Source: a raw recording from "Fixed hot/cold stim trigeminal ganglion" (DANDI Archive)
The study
Two-photon calcium imaging in larval zebrafish while flowing water is warmed and cooled in a fixed sequence, targeting the trigeminal ganglion, which holds the somatosensory neurons of the head; the description also names the lateral hypothalamus.

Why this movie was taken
One of many recordings, several planes per fish, each with its own run. Fish 79, 5 days post fertilisation, nac -/-; Elavl3-H2B:GCaMP6s (neuronal nuclei, brighter as calcium rises). Plane index 1, aimed at the trigeminal ganglion; neighbouring brain and ganglia may be included, and no structure is labelled. "vglut" in the file name may mean a second label. Single greyscale panel, 0.434 µm pixels (field about 167 µm), 198 frames of 5.4 s (13 raw frames averaged), 0-1073 s; brief events are blurred. Fixed contrast, light smoothing, no motion or bleaching correction; sideways or depth shifts can mimic activity. Orientation may be rotated or mirrored. Temperature, roughly linear between: 0 s 25.0 °C, 27 s 24.4, 77 s 19.0, 105 s 25.6, 136 s 24.7, 162 s 31.1, 195 s 29.3, 225 s 34.1, 252 s 32.6, 321 s 32.0, 398 s 20.7, 415 s 19.0, 499 s 18.3, 543 s 25.1, 627 s 25.7, 664 s 32.6, 734 s 32.4, 807 s 26.0, 868 s 24.6, 922 s 18.9, 971 s 18.3, 1008 s 29.0, 1023 s 29.3, 1052 s 26.0, 1073 s 32.0.

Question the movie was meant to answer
Do nuclei in this plane change brightness with water temperature, and if so which, when, and with heating, cooling or both?

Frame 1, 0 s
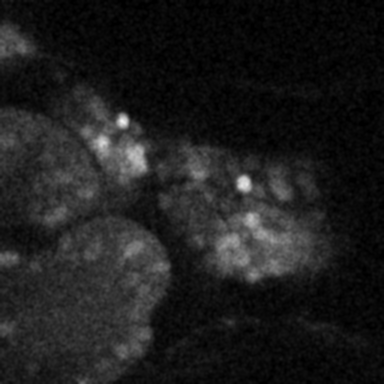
Trigeminal sensory neurons keep their cell bodies in paired ganglia just outside the brain, sending one branch to the skin of the head and another into the hindbrain. In other work, some of these cells carry heat-gated channels such as TRPV1 and TRPA1. Warming opens the channels, the cell depolarises and fires, and calcium enters. Calcium reaching the nucleus brightens H2B-GCaMP6s, which rises and falls over seconds, so it reports sustained firing better than single spikes. Cooling could excite other cells or simply release warm-driven ones; the alternating warm and cold episodes can separate these, and repeats will test reliability.

Here the brain forms two rounded lobes with a dim, fairly even label, and outside it, across a dark gap, lie a compact cell group against the brain edge and a larger one farther lateral. One or both probably include trigeminal neurons, but neighbouring cranial or lateral line ganglia are possible. At 25 °C, before any stimulus, most nuclei in these groups are dim to moderate, while one small round nucleus in each is far brighter. Those two may be active, but strong reporter expression, unhealthy cells or a second label would look the same in one frame, so this serves only as the baseline.

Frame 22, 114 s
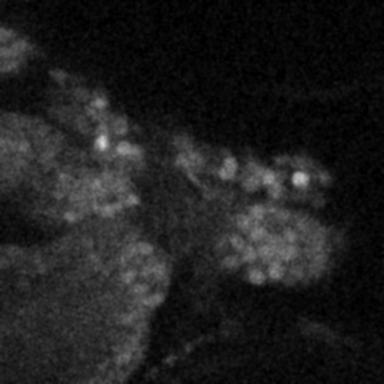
Two sensory neurons, one in each cell group outside the brain, behave as though cooling excites them. Their nuclei were bright at the start, faded by 22 s at about 24.5 °C, climbed through 38 and 54 s as the water cooled, peaked near 19 °C at 76 s, and were dim again at 98 s once it had rewarmed to about 24 °C. Sustained calcium entry during cooling, probably through a cold-sensitive conductance, would explain this. The reversal argues against my earlier alternatives of constant strong expression, sick cells or a second label, though the bright start at 25 °C remains unexplained.

Fainter neighbours join later and colder. The strip nucleus just lateral to the main cell rises steadily from about 44 to 71 s, and an inner medial one from about 60 to 82 s; both are back to their starting level by about 98 s. The surrounding anatomy is almost unchanged, so these are probably weaker or higher-threshold cold responses. One nucleus in the brain also brightens at 76 s.

By 114 s a large depth shift, under way from about 109 s, has brought different cells into the plane. The bright far lateral nucleus was already brightening at 103 s, before most of that shift, so a warming response is possible, but depth cannot be excluded.

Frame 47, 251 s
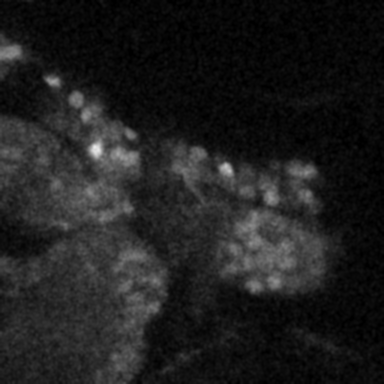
Neurons in the centre of the dense, round lateral cluster fire in brief bursts during strong heating rather than tracking the temperature. The central nucleus stays near its neighbours' level at 136 and 158 s, even as the water warms to about 30 °C. It builds up from 202 to 212 s, at about 31-33 °C, and is back near its resting level by 218 s although the water is still warming. The centre flashes again at 229 s, near 34 °C, and has faded by 234 s. A channel held above a heat threshold should not switch off this quickly, so intermittent firing promoted by heat, arousal or attempted movement fits better; the tissue jumps sideways by about 1 µm as each burst begins.

In the far lateral strip, one nucleus brightens from about 147 s as the water warms past 27 °C but stays dim through the hotter period after 207 s, so it is not a simple heat detector. Another peaks at 207 s, and a neighbouring pair is bright from about 223 to 245 s. Depth shifts at 163-196 s and from 223 s could shape all three. Another strip nucleus and several at the outer edge of the medial group stand out only from about 240 s; a delayed or cooling-related response is possible. The bright medial nucleus beside the brain persists through most temperatures, so it is not clearly heat-driven.

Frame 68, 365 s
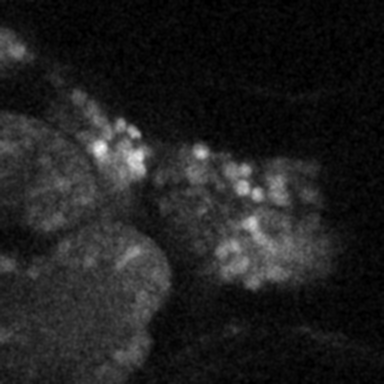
A neuron at the brain-side end of the lateral strip probably responds to the start of cooling. Its nucleus stays dim through the plateau near 32 °C (272 to 316 s), climbs at 321 and is bright at 327 s, when the water has dropped only about 1 °C, and stays so at 349 s before easing slightly by 365 s. A response this early suggests sensitivity to falling temperature or release from warm-driven inhibition, rather than a cold threshold. A thin nucleus at the outer edge of the medial group is also brightest at 327 s, but it had been climbing since about 260 s while the water stayed warm, so cooling onset does not explain it.

Four mid-strip nuclei stand out clearly by 365 s, near 25 °C, some having begun to climb gradually from about 340 s. They may need deeper cooling, but far lateral strip cells fade as they appear, so a depth shift could contribute.

The dense cluster shows no lasting response to sustained warmth. Its central nucleus flashes once, for a single 5 s step at 283 s, with a small sideways jump of the tissue and no temperature change, which points to movement-related or spontaneous firing. Brain outlines also change between 251 and 272 s, so the strip nucleus seen only around 251 s probably left the plane.

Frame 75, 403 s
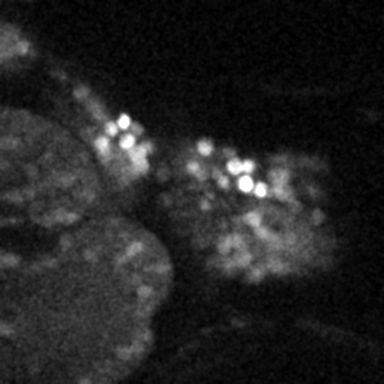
Cooling now recruits sensory neurons one after another in both groups outside the brain. Of the four mid-strip neurons, one brightens sharply by 370 to 376 s (about 24-25 °C). The adjoining pair climbs more gradually, and the most lateral is strong only by about 400 s, near 20 °C. In the medial group, an outer-edge nucleus rises from about 381 s, followed by an inner one at 392 s and a third by 403 s. This order suggests graded cold thresholds or different cooling-rate sensitivities, probably with calcium entry during sustained firing; reporter lag and expression could exaggerate the differences. The brightest nuclei are clipped, so their plateaus cannot show whether they adapt.

The thin outer medial nucleus fades, while the early strip responder stays fairly steady, fitting a separate response to cooling onset. The brain and dense cluster change much less, despite small shifts, so depth movement now poorly explains the four mid-strip cells. Several fainter strip nuclei emerging around 392 s remain weaker candidates.

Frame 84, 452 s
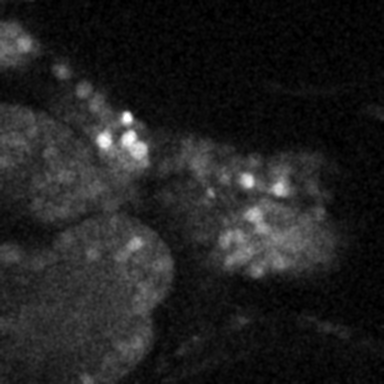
Many cold-excited sensory neurons appear to adapt once cooling stops, although the water stays near 19 °C. In the lateral strip, the adjoining pair and the most lateral of the four neurons are already dimmer at 414 s, and the most lateral one, recruited last, has largely faded by 436 s. The early cooling-onset responder also fades by then. The first of the four to brighten lasts longest, clearly declining only by 447 to 452 s. A simple cold threshold would keep these cells firing, so rate sensitivity or adaptation, perhaps through channel inactivation, now fits better than the graded thresholds I suggested; nuclear calcium clearance probably stretches the decline.

In the medial group one nucleus fades by about 425 s, while two that cooling recruited, the outer-edge cell and the outer member of the inner pair, stay near clipping, which suggests more sustained cold signalling. The group's other two bright nuclei were almost as bright near 32 °C before cooling began, so they probably have high resting calcium or strong expression and say little about cold. A more lateral strip nucleus is conspicuous from 436 s after a slow climb through the cooling. Some brain nuclei and the chain beyond the medial group also change, so slow depth drift may contribute, though the dense cluster remains fairly steady.

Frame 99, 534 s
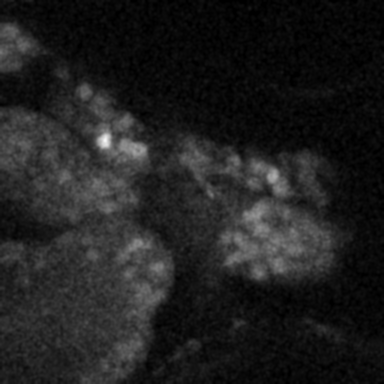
One medial-group neuron signals cold persistently, then quietens as warming removes the drive. The outer-edge nucleus stays near clipping through the plateau at 18-19 °C to 512 s, then falls through 523 s, at about 22 °C, and has lost most of its brightness by 534 s. The inner pair's outer member adapts partly instead: it eases from about 452 s while the water is still cold and drops back fully during the first warming. Sustained channel opening with little adaptation would explain the outer-edge cell, although clipping could hide some. The pair's other member and the innermost nucleus stay bright at 523 s, as they were before the cooling, so they are not clearly cold-driven. A neuron in the chain beyond the group joins late, bright from 468 to 507 s and dim by 523 s.

In the strip, the bright neuron nearer the medial group fades between 479 and 507 s, mostly before warming, supporting adaptation. Farther laterally, another neuron emerges at 490 s and is brightest at 523 s. Rewarming may boost it, but its earlier onset argues against a purely warm response.

By 534 s, near 24 °C, brain and dense-cluster textures have changed together, so a depth shift probably exaggerates the final dimming.

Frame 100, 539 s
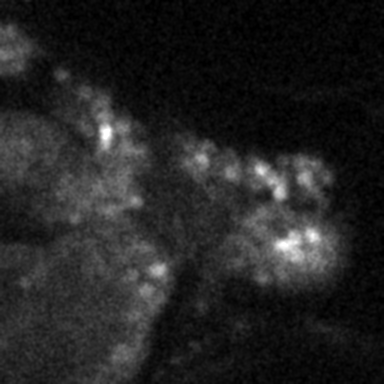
The tissue has moved abruptly as the water rewarms through about 24.5 °C, so different cells now occupy the plane. A slower depth shift was already visible at 534 s; then, within one 5 s step, the thin process below the strip disappears, the medial group's outer pair gives way to dimmer tissue, and nuclei change along the brain edge and strip. Neurons responding to warming would not replace anatomy across so many structures at once. Similar depth excursions followed each earlier heating, around 114, 180 and 234 s, so a lagging thermal expansion is likely, and the abrupt step here may add a movement of the fish.

Several neurons in the centre of the dense cluster are now very bright, while its brain-side part is dimmer. Central cells there burst briefly at 202-212, 229, 256 and 283 s, at about 31-34 °C and each time with a small tissue jump. If the same cells are bursting now, near 24.5 °C, heat is not required and movement or arousal is the likelier trigger, though without a baseline at this depth high resting calcium remains possible. The bright medial nucleus is now elongated, by overlap or motion during the frame, so its persistence is uncertain.

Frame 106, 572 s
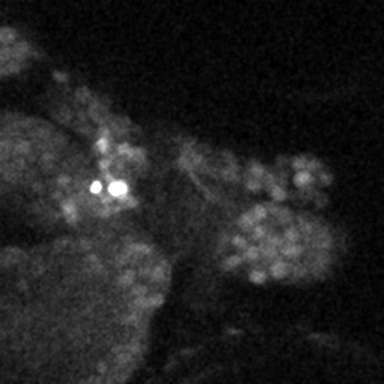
Several neurons at the border between the brain and the medial group fire together without a temperature cue. Two round nuclei, the larger possibly two touching cells, go from near-background at 561 s, with a slight rise at 566 s, to clipping at 572 s, and fainter neighbours brighten too. The water is steady near 25 °C, the tissue does not jump, and the strip and dense cluster barely change, so a depth shift is unlikely. Shared input or a spontaneous or touch-evoked burst could recruit them, and a delayed response to rewarming is less likely.

The dense cluster's bright centre has faded by 550 s although the plane is still displaced, so the 539 s brightness was probably mostly a burst of firing lasting about 10 s, and not a new set of bright cells that stayed in view. Its brevity makes it a poor candidate for signalling the rewarming itself. An inner strip neuron keeps dimming from 556 to 572 s, probably clearing calcium, while the far lateral one stays bright with slight easing, consistent with slow decay after rewarming or a high baseline.

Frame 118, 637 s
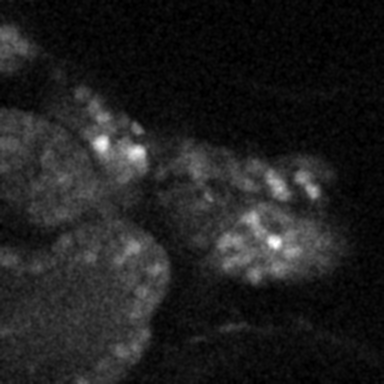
A neuron near the centre of the dense cluster bursts again at the start of rewarming. Its nucleus is inconspicuous at 626 s, just before the ramp, and very bright at 637 s, at about 27.6 °C, while the brain outline and main medial nuclei barely change and the tissue hardly moves, so this is firing and not a depth shift. A nucleus in this place also flashed at about 31-34 °C, and the centre of the cluster near 24.5 °C, each time for 5 to 15 s. Such brief bursts over a wide range do not encode temperature; warming may make them likelier through arousal or attempts to move. Two adjoining pairs in the strip brighten modestly in the same step and could be warming-driven, but this is one time point.

At steady 25-26 °C, an outer medial nucleus had brightened gradually as the plane settled back, so slow drift explains it better than heating. A brain nucleus flashes at 605 s and is nearly dim by 615 s, probably spontaneously.

The two clipped border nuclei vanish by 583 s without any abrupt change in the anatomy around them. The brain nucleus at 605 s fades just as fast, so calcium signals here can clear within about 5 s and the border burst was probably real firing.

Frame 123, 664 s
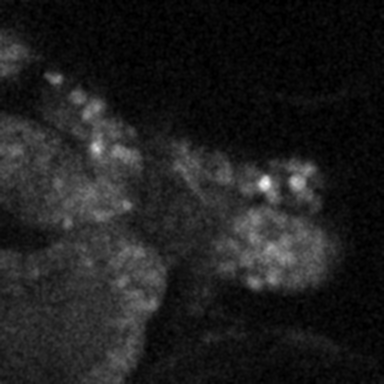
Strong warming probably excites a neuron in the far lateral strip, and perhaps a second, one in each of the pairs noted at 637 s. As the water climbs from about 28 to 32.6 °C, the less lateral one brightens steadily to 664 s, while the more lateral one peaks around 654 s and then eases. Their partners fade, so the pairs do not respond as units. Heat-gated calcium entry would fit the first well. The second is less certain, because a nucleus in that place was also bright at 599-615 s in steady 25-26 °C water. The far lateral pair that peaked at 229 s lay about 5 µm away and is probably different cells.

The plane is also drifting in depth: brain tissue spreads toward the medial group, the thin process lengthens, and nuclei appear in the chain. The dimming of the medial group's bright nuclei therefore need not mean that warming silences them.

The central cluster neuron is inconspicuous by 643 s, bright again at 654 s with neighbours as the tissue jumps slightly, then dim at 659 s. Such rapid reversals suit intermittent, movement-linked bursts.

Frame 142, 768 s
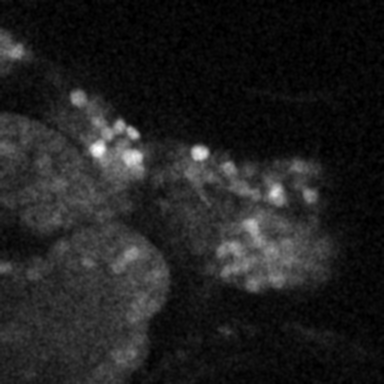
A neuron at the brain-side end of the lateral strip is again probably excited by the start of cooling. Its nucleus is only moderately bright at 735 s, near 32 °C, then climbs at 752 s and is very bright by 763-768 s, at about 30-31 °C, while the thin process below, the dense cluster and the brain edge barely change. It lies within about 2 µm of the responder at 327 s and has the same timing, so it is probably the same cell. A repeat while the water is still warm favours sensitivity to falling temperature, or release from warm-driven inhibition, over a cold threshold. Small nuclei at the outer edge of the medial group also strengthen, less distinctly.

During the preceding plateau near 32.5 °C, one of the two far lateral neurons stays bright to 697 s, suggesting sustained warm signalling, whereas its more lateral companion dims by 681 s. The plane then settles back in depth between 697 and 719 s, changing the brain, medial group and cluster together, so the brighter cell's disappearance and the medial brightening cannot be read as temperature responses. The central cluster nucleus bursts at 686 and again at 714 s, each with a sideways jump of about 1 µm at constant temperature, which fits movement better than heat.

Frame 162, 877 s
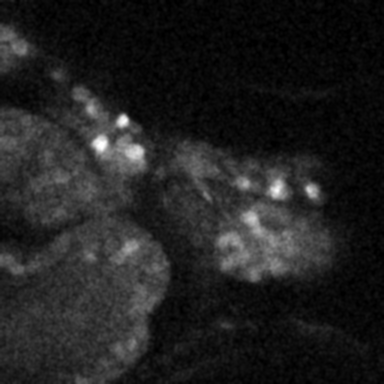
Sensory neurons in the lateral strip signal the cooling itself more than the temperature reached, and this second descent supports that reading. The cooling-onset neuron is still bright at 784 s (about 28 °C), weakens by 806 s (about 26 °C) and is nearly lost by 822-839 s, once the water levels off near 25 °C. In the first, longer descent it lasted until about 19 °C, so its activity tracks falling temperature, probably through rate-sensitive or adapting channels. A mid-strip neuron follows in sequence, peaking at 806 s and fading by 839 s; a similar recruitment came near 24-25 °C before. A modest recovery by 877 s, as cooling resumes, is one time point.

An outer-edge medial neuron brightens by 806 s but stays bright on the plateau, suggesting sustained drive, while its thin neighbour fades.

The far lateral pair brightens by 861 s, before fast cooling. The process below the strip fades around 822 s and returns, so depth could contribute. A nucleus beside the dense cluster flashes at about 850-855 s in nearly steady water and fades over the next 10 s, perhaps spontaneously.

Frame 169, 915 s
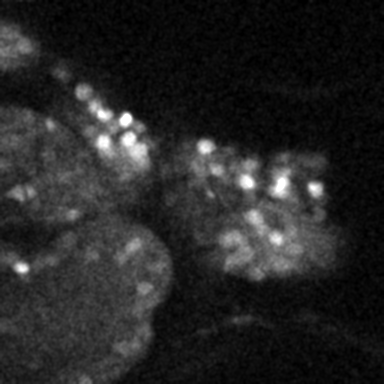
Renewed fast cooling re-engages sensory neurons in the lateral strip, and central neurons now join them. A mid-strip neuron climbs steadily from 877 s (about 23.7 °C) and is near clipping by 904 s, extending the recovery I had called one time point. A brain-side strip neuron is indistinct until 888 s, appears at 893 s (about 22 °C), is bright by 904 s and then roughly level. The process below and the rest of the tissue hold steady meanwhile, so cooling-driven calcium entry is likelier than depth movement. It sits where the earlier cooling-onset neuron did, within about 2 µm, so its return supports rate sensitivity, but starting 2-3 °C into this ramp means that drop size or recovery from adaptation probably matters too.

In the medial group, an inner neuron and others in the chain strengthen by 904-915 s. A brain nucleus by the fold between the lobes rises from 888 s and stays bright, and upper-lobe cells stand out by 904 s; they could receive cold input, or reflect arousal. The cluster's central nucleus flashes at 915 s, near 20 °C, where it had burst in warm water before, with little tissue movement. Firing in both cold and heat fits arousal or motor drive, perhaps shared with these brain cells, better than thermosensation.

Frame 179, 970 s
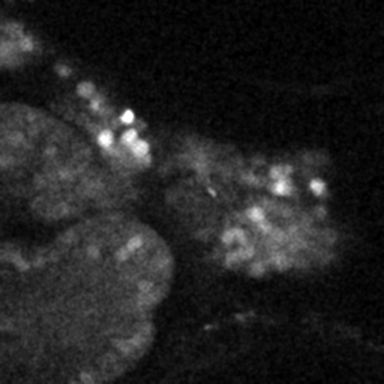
Two modes of cold signalling now separate again, as in the first cold episode: lateral-strip neurons adapt while medial-group neurons keep signalling. With the water settled near 18-19 °C from about 922 s, the mid-strip neuron is still bright at 926 s, dimmer at 931 s, faint by 942 s and lost in its surroundings by 953 s, while the process below and the dense cluster look similar. Inactivating channels or spike adaptation would explain this better than a fixed cold threshold, with nuclear calcium clearance prolonging the fall. The brain-side strip neuron has largely faded by 926 s, but a chain nucleus and the cluster nucleus dim in the same step, so the small tissue shift may exaggerate its loss.

In the medial group the outer-edge cell stays clipped to 970 s, and the adjoining pair's outer member, recruited again near 20 °C, eases only slightly after 959 s. This repeat supports sustained cold drive in these two cells, though clipping could hide some adaptation. The other two bright medial nuclei look much the same in warm and cold water whenever the plane is at this depth, so they are not evidence for it. Two far lateral neurons also remain bright. The fold nucleus in the brain dims sharply by 926 s, fitting a transient cooling or arousal signal.

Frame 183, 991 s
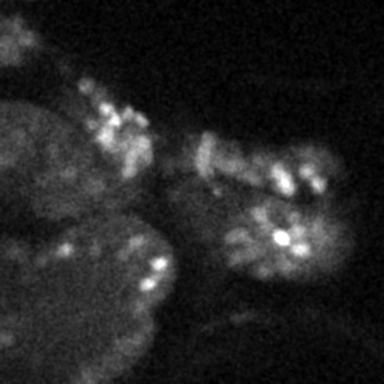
Rewarming again withdraws the drive from cold-signalling medial neurons. The adjoining pair's outer member weakens from 980 s and is much dimmer by 986 s, at about 22 °C, while the outer-edge cell only begins to fall; the process below the strip is still present. This resembles 523 s and supports cold-dependent firing. In the lateral strip, one far lateral cell dims as its neighbour brightens to 986 s. That neighbour had begun to rise near 959 s in steady cold water, much as another did at 490 s, so rewarming can only be boosting it.

At 991 s, near 24 °C, the fish probably moves: the tissue jumps sideways by more than 1 µm and different depths are smeared into one image, which replaces medial nuclei, draws out an elongated structure at the strip's brain-side end and shrinks the process to a spot. A similar abrupt step came at 539 s, also during rewarming.

The dense cluster's bright centre appears with this jump, as it did at 539 s and in most of its earlier bursts, so firing linked to movement is likelier than a recurring high-baseline plane or a temperature signal. A pair at the brain edge, faint at 986 s before the jump and very bright at 991 s, may take part in the same motor or arousal event.

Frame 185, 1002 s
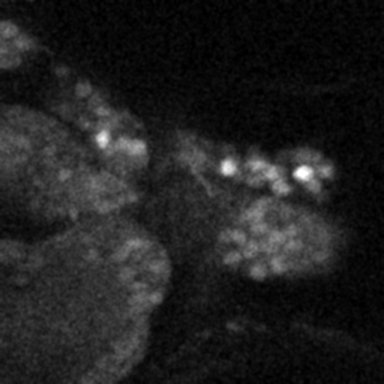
The tissue is sliding farther from its resting depth while the water keeps warming, from about 26 to 28 °C, so most of the fading here is not neurons falling silent. The smear of 991 s clears by 997 s, breaking up the elongated structure, and the thin process below the strip is in view again by 1002 s, but brain and medial-group anatomy move steadily toward the layout that followed earlier heating ramps. The dense cluster's centre is reduced to one bright nucleus at 997 s and gone by 1002 s despite continued warming, so it marked a burst of about 10 s and not the temperature. The brain-edge pair drops sharply by 997 s; fast falls also occurred at still depth at 583 and 615 s, so this may have been real, brief firing at the time of the movement.

A far lateral strip neuron is the best candidate for warm excitation: its nucleus brightens progressively from 991 to 1002 s while its outer neighbour dims, perhaps through warm-gated calcium entry. A nucleus in this place was also bright after rewarming to 25 °C at 545 s, when the plane was displaced too, so depth may account for part of it. The mid-strip nucleus conspicuous only at 1002 s could be warming-driven or newly in plane.

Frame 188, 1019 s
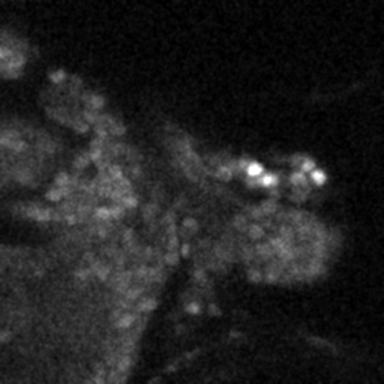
The whole tissue keeps sliding in depth while the water levels off near 29 °C, so most changes here reflect new cells entering the plane rather than altered firing. The medial group's bright nuclei weaken at 1008 s and are replaced by 1013 s, brain tissue spreads across the gap, and small nuclei appear between brain and dense cluster by 1019 s. Earlier excursions also reached their maximum up to about 20 s after heating ended, so the movement lags the water; slow thermal expansion of the mount or a slow posture change would both do this. This is the largest excursion so far, after one of the largest rapid temperature rises.

A mid-strip pair is the best remaining candidate for warm excitation: its inner member brightens at 1008 s, before the largest shift, and both are very bright by 1019 s. Meanwhile the nucleus beside it toward the brain fades, and the far lateral neuron dims as its outer neighbour brightens. These opposite changes could equally come from depth, weakening the warm-excitation reading I favoured for the far lateral cell.

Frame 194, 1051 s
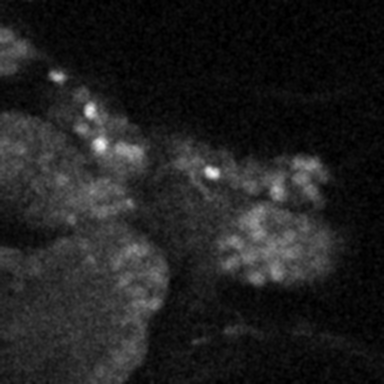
The tissue is sliding back to its earlier depth as the water cools from about 29.3 to 26 °C: small nuclei between brain and dense cluster fade by 1046 s, the brain lobe regains its rounded edge and the thin process below the strip is distinct again. Earlier excursions relaxed in the same way even when the water stayed warm, for example after 675 s, so this return probably reflects lagging expansion or posture relaxing and need not be caused by the cooling.

The mid-strip pair dims first, its outer member from 1024 s and its inner from 1029 s, while nearby anatomy is still similar. Loss of warm-driven calcium entry, or adaptation, could explain this, but the outer cell falls almost at the temperature peak.

A brain-side strip neuron emerges at 1035 s, near 28 °C, strengthens at 1040 s before the main shift, and is very bright by 1046 s. Its timing resembles cooling onset, but it lies about 9 µm from the cooling-onset neuron of the earlier descents, next to the thin process, so it is probably a different cell, and movement may exaggerate its rise. Medial-group nuclei brighten successively from 1040 s, but as that anatomy re-forms too, cooling-driven firing cannot be separated from their return to the plane.

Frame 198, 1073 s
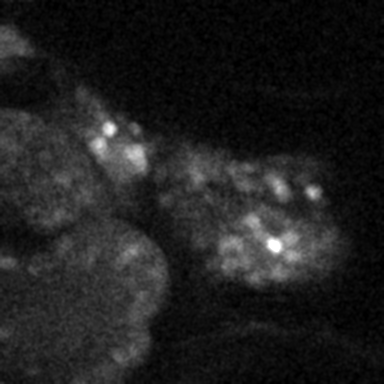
A neuron in the centre of the dense cluster fires strongly at 1073 s, as fast heating reaches about 32 °C and the whole tissue lurches sideways by more than 1 µm. Its nucleus is indistinct from its surroundings through 1068 s (about 30.2 °C), then clips, with two lateral neighbours modestly brighter, while the cluster and brain outlines keep their shape. Nuclei here have burst for 5 to 15 s about a dozen times, mostly in warm water but also near 24 °C on rewarming and near 20 °C during cooling, and usually as the tissue jumped. That pattern fits attempted movement, or sensory neurons stirred by it, promoted by heat but not encoding it. A medial-group neuron brightens in the same step, which fits a shared drive; the recording ends before either can be followed.

The brain-side strip neuron seen at 1035-1051 s vanishes by 1057 s. Cooling reverses then, but the plane also returns to its resting depth in the same step, so loss of drive and loss of the cell from view cannot be separated. The chain nucleus and the process near the strip fade as that depth change completes. The far lateral neuron bright from 1057 s stays fairly steady, so it does not track the ramp.

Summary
Sensory neurons outside the brain probably detect skin temperature through thermally gated channels and carry it inward; sustained firing lets calcium into the nucleus, brightening the reporter. Here the clearest responders are driven by cooling. One strip neuron and one at the outer edge of the medial group brightened from 38 to 76 s as water fell to 19 °C, dimmed by 98 s, and did so again in both later descents at the same positions. The long descent recruited strip neurons successively from 327 to 403 s. Most faded by 452 s though the water stayed cold, which fits adaptation or rate sensitivity. The outer-edge medial neuron stayed bright to 512 s and again to 980 s, and fell on rewarming; a second medial neuron, recruited near 20 °C, eased partly during the first cold plateau and held better in the second. Two other bright medial nuclei were bright at every temperature when in plane, so they are not cold responders.

Warm responses were few: far lateral strip cells at 637-697 s and 991-1019 s are the best candidates. Cells in the centre of the dense cluster burst about a dozen times for 5-15 s, at 20 to 34 °C, usually as the tissue jumped sideways, so they follow movement or arousal better than heat. The plane also slid in depth after each of the six completed heating ramps and relaxed over the next 15 to 50 s, so many apparent changes are cells entering or leaving view.

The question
The movie answers partly. Some nuclei do change with temperature. Cooling is well supported: strip neurons at 38-87, 327-409 and 877-921 s, fading during cold plateaus (414-452, 926-953 s), and two medial neurons active through the cold and falling at 512-534 and 980-991 s. These changes occurred mostly while the plane was at its resting depth, repeated, and cold-recruited cells also appear in neighbouring planes of this fish. Heating is weaker: far lateral candidates coincide with depth excursions, and one was also bright in steady 25 °C water. The cluster bursts should not be counted as heat responses. I found no cell clearly excited by both heating and cooling. Which nuclei are trigeminal cannot be determined; in other work the trigeminal ganglion lies close to the anterior lateral line ganglion (PMC10423815). Some brain cells joined cooling but inconsistently.

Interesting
1. A brain-side strip neuron brightened when cooling began from near 32 °C (327 and 752-768 s), while the water was still warm, and again at 893-915 s. It may encode falling temperature or release from warm-driven inhibition. Confidence is fairly good that it is one cell, since the three positions agree within about 2 µm; a similar event at 1035-1051 s lay 9 µm away and is probably another cell. Ramps of equal rate from different starting temperatures, imaged in volume, would test the coding.

2. Adapting cold signals dominated the strip, and more sustained ones two medial neurons. These may be different ganglia or cell types using different channels; zebrafish lack TRPM8 (PMC6382835), so the receptor is open. Confidence is moderate for the time courses and low for the cause, since clipping could hide medial adaptation. Long cold holds with a depth-stable red nuclear label, ganglion markers and channel knockouts would help.

3. Dense-cluster bursts began with sideways jumps averaging about 0.9 µm, against about 0.3 µm for ordinary frames, and the same held in two neighbouring planes. They may be lateral line or vestibular afferents stirred by attempted swimming. I am confident of the association and not of the cell type; some bursts came without a clear jump, so movement alone is not enough. Tail tracking, or paralysed fish, would separate motor drive from motion.

4. The depth excursions lagged heating by up to about 20 s and relaxed even when the water stayed warm. Lagging thermal expansion of the mount or a postural reflex could cause this. I am confident of the movement, not its cause. Beads in the agarose, and paralysed versus unparalysed fish, would separate them.

